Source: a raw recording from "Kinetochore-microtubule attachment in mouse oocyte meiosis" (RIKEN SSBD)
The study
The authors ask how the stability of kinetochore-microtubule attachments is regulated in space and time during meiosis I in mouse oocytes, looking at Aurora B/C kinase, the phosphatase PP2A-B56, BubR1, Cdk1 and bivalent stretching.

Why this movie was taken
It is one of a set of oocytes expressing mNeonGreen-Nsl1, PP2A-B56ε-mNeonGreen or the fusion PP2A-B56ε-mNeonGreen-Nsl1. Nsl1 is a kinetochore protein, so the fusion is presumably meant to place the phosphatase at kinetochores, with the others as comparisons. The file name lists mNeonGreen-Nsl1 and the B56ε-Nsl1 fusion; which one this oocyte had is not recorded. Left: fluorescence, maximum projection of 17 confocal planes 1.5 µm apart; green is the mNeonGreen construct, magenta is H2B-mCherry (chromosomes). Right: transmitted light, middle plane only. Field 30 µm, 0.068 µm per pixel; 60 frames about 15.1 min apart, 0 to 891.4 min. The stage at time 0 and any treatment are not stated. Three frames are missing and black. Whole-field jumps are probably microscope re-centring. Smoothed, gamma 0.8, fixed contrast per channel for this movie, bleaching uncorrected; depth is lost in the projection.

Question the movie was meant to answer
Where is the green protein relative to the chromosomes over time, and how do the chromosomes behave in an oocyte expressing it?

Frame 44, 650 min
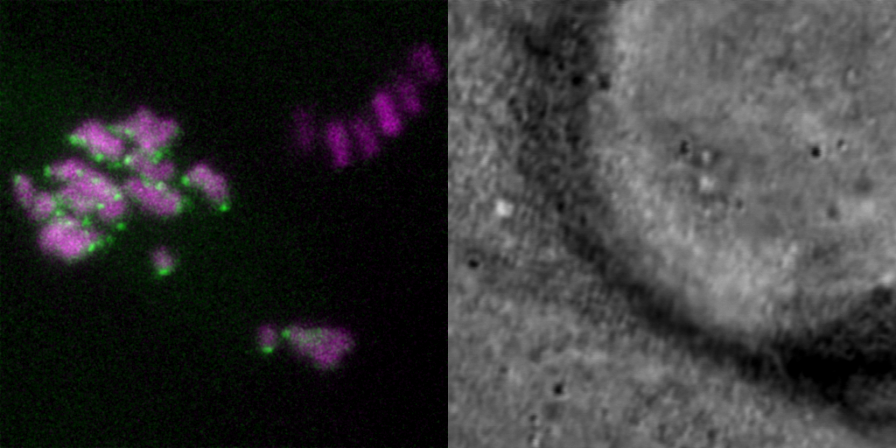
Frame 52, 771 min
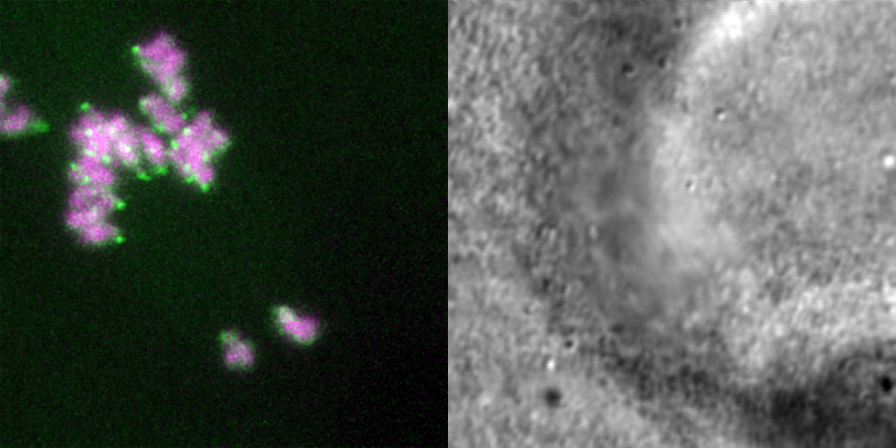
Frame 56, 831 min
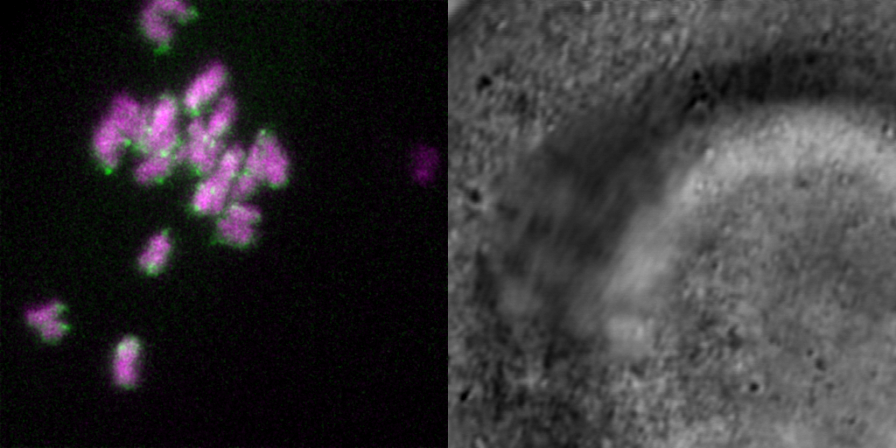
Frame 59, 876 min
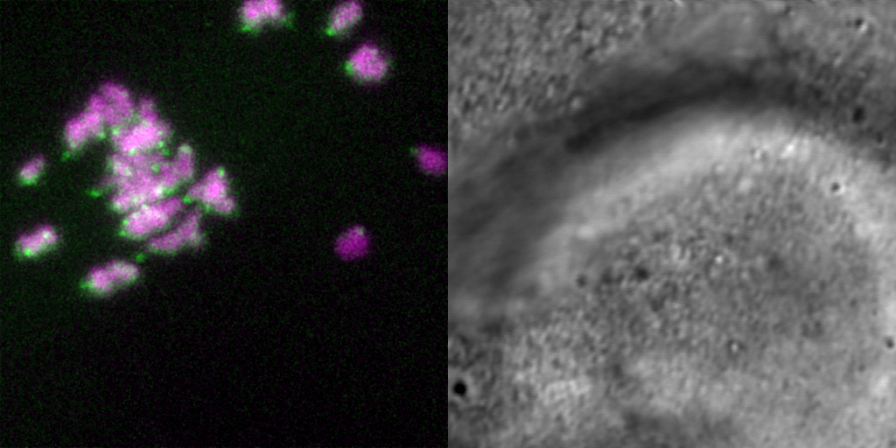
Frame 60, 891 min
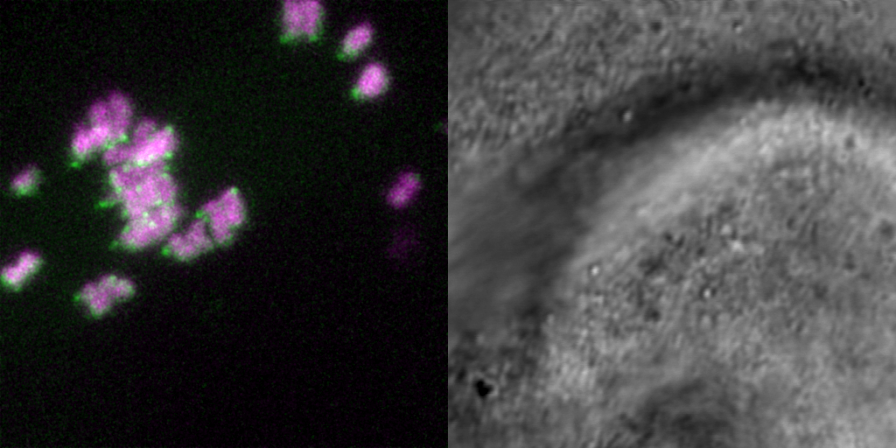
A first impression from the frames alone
Single chromosomes in meiosis II carry kinetochores at opposite tips, a geometry like meiosis I bivalents. Seen: at 635-650 min a separate body beside the group has one focus at each end, roughly 3 µm apart. At 831 min another isolated body shows the same, so crowding in the main group cannot explain these. At 408 min, by contrast, a trailing dumbbell had its focus near the middle. Known: mouse chromosomes are telocentric, so sister kinetochores of a meiosis II dyad normally sit close together, with arms splayed. Inference: the pericentromere may be strongly stretched, sister centromeres may have parted while distal arms stay joined, or some homologues may never have disjoined at anaphase I. Extra phosphatase protecting cohesin is one speculative cause. Two overlapping chromatids in the projection remain possible.

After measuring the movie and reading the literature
One meiosis II chromosome with widely separated kinetochores
After the first meiotic division in one mouse oocyte, one free chromosome kept its two attachment points about 3.2 µm apart at opposite tips for about an hour, roughly twice the published normal spacing, most likely because its sister chromatids were loosening, though its depth and its DNA content are not known well enough to be sure.

The general claim fails. Of 77 readings of isolated bodies, 10 had foci at opposite tips, and random points on the same outlines would give about 9.5. The 831 min example shrinks from 2.5 to 1.7 µm in one frame. Depth and cohesion cannot be tested in these projections, and the construct is not recorded, so no cause can be assigned.

One chromosome still deserves a look. In all four usable frames from about 589 to 650 min, body A carried a focus near each tip, 3.04-3.30 µm apart, and it then joined the main group. The second focus was weak in frame 42, and frames 43 and 44 had extra, fainter ones. The green construct had accumulated over the chromatin of one cell and barely over the other, and by that measure A belongs with the main group.

A maximum projection can only shorten a true distance between two points, but it can pair foci from different depths. That could produce the single-frame cases. It is less likely for A, which kept its spacing for an hour, although successive frames of one body are not independent.

Live metaphase II chromosomes elsewhere average 1.6 ± 0.2 µm between centromeres, so A is about twice as wide; Nsl1 lies slightly further out than CENP-C (inference). Its share of the cell's H2B is 4.2-6.0%, near the 5% of an average dyad and below the 10% of an average bivalent. This is weak evidence: single meiosis I bivalents, expected near 5%, read 3.8-9.0%, and a bivalent of the smallest chromosomes would also hold about 5%. Its spacing also falls within the meiosis I range. An unsegregated small bivalent is therefore not excluded.

I favour a dyad under tension with a stretched or failing pericentromere, at about 50%. Small single-focus bodies nearby (1.2-1.9% of H2B) and a pair that parts and meets again are consistent with weak sister cohesion, but small dyads could account for some of them. Two separated chromatids moving together is the main rival.

The nearest paper that I opened, PMC5454377, already describes doubled sister spacing and premature separation in aged mouse eggs. What is left is one live example. Distal arm cohesion, as in Peromyscus, is untested. No other movie shows a persistent case: L9 and L2 fall below the random expectation and L5 is uninformative. The original z-stack, and spreads with REC8, would decide it.

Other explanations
1. Two separated sister chromatids lying end to end or moving together, about 27%. For: small single-focus bodies nearby; a frame 37 body with an H2B gap. Against: steady spacing and no clear gap in A.
2. An unsegregated bivalent, about 10%. An average one should hold about 10% of the H2B and A holds 4.2-6.0%. But a bivalent of the smallest chromosomes would hold only about 5% (established chromosome sizes), and 3.2 µm is within the meiosis I range, so a small one is not excluded.
3. Sisters parted at centromeres and joined along distal arms, about 8%. For: foci at the tips. Against: no cohesion marker, and arm cohesion is normally lost at anaphase I (established knowledge).
4. Chance overlap in depth or misassigned foci, about 5% for A, given four steady frames. It is enough to explain the single-frame cases.
Extra phosphatase as a cause is untested, because the construct is not recorded.

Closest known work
Nearest: PMC5454377 (opened by passages). Sister kinetochore distance doubles in eggs of aged mice, with premature sister separation in 63% against 8% of young oocytes. Same in kind; differs in cause and method (fixed, monastrol). Left as new: only one live example in a construct-expressing oocyte of unrecorded age.
PMC6680117 (opened by passages): live oocytes with CENP-C-EGFP and H2B-mCherry, metaphase II mean 1.6 ± 0.2 µm. Similar imaging; A is about twice that, with a different kinetochore marker.
PMC11876576 (opened by passages): Peromyscus meiosis II chromosomes held at a distal end with kinetochores further apart. Similar outline; depends on a second satellite block.
PMC8629431 (opened by passages): cleaving centromeric REC8 parts sister kinetochores to a median of 0.71 µm in meiosis I bivalents. Differs in stage and scale.
PMC12436617 (opened by passages): separase control and single chromatids; no matching geometry in the passages read.
PMC5347135 (abstract only): single chromatids in aged human metaphase II.

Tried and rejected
A low-threshold focus detector marked chromatin texture and was discarded. The tip criterion over all bodies was tested against random points and showed no excess, so the general claim was dropped. Spacing inside the main plate was not measured: rods there reach about 6 µm with foci inside them and may be two dyads in line. Comparison with the L5 plate was visual only. Transmitted light did not assign chromosomes to cells, so the green/red chromatin ratio was used.

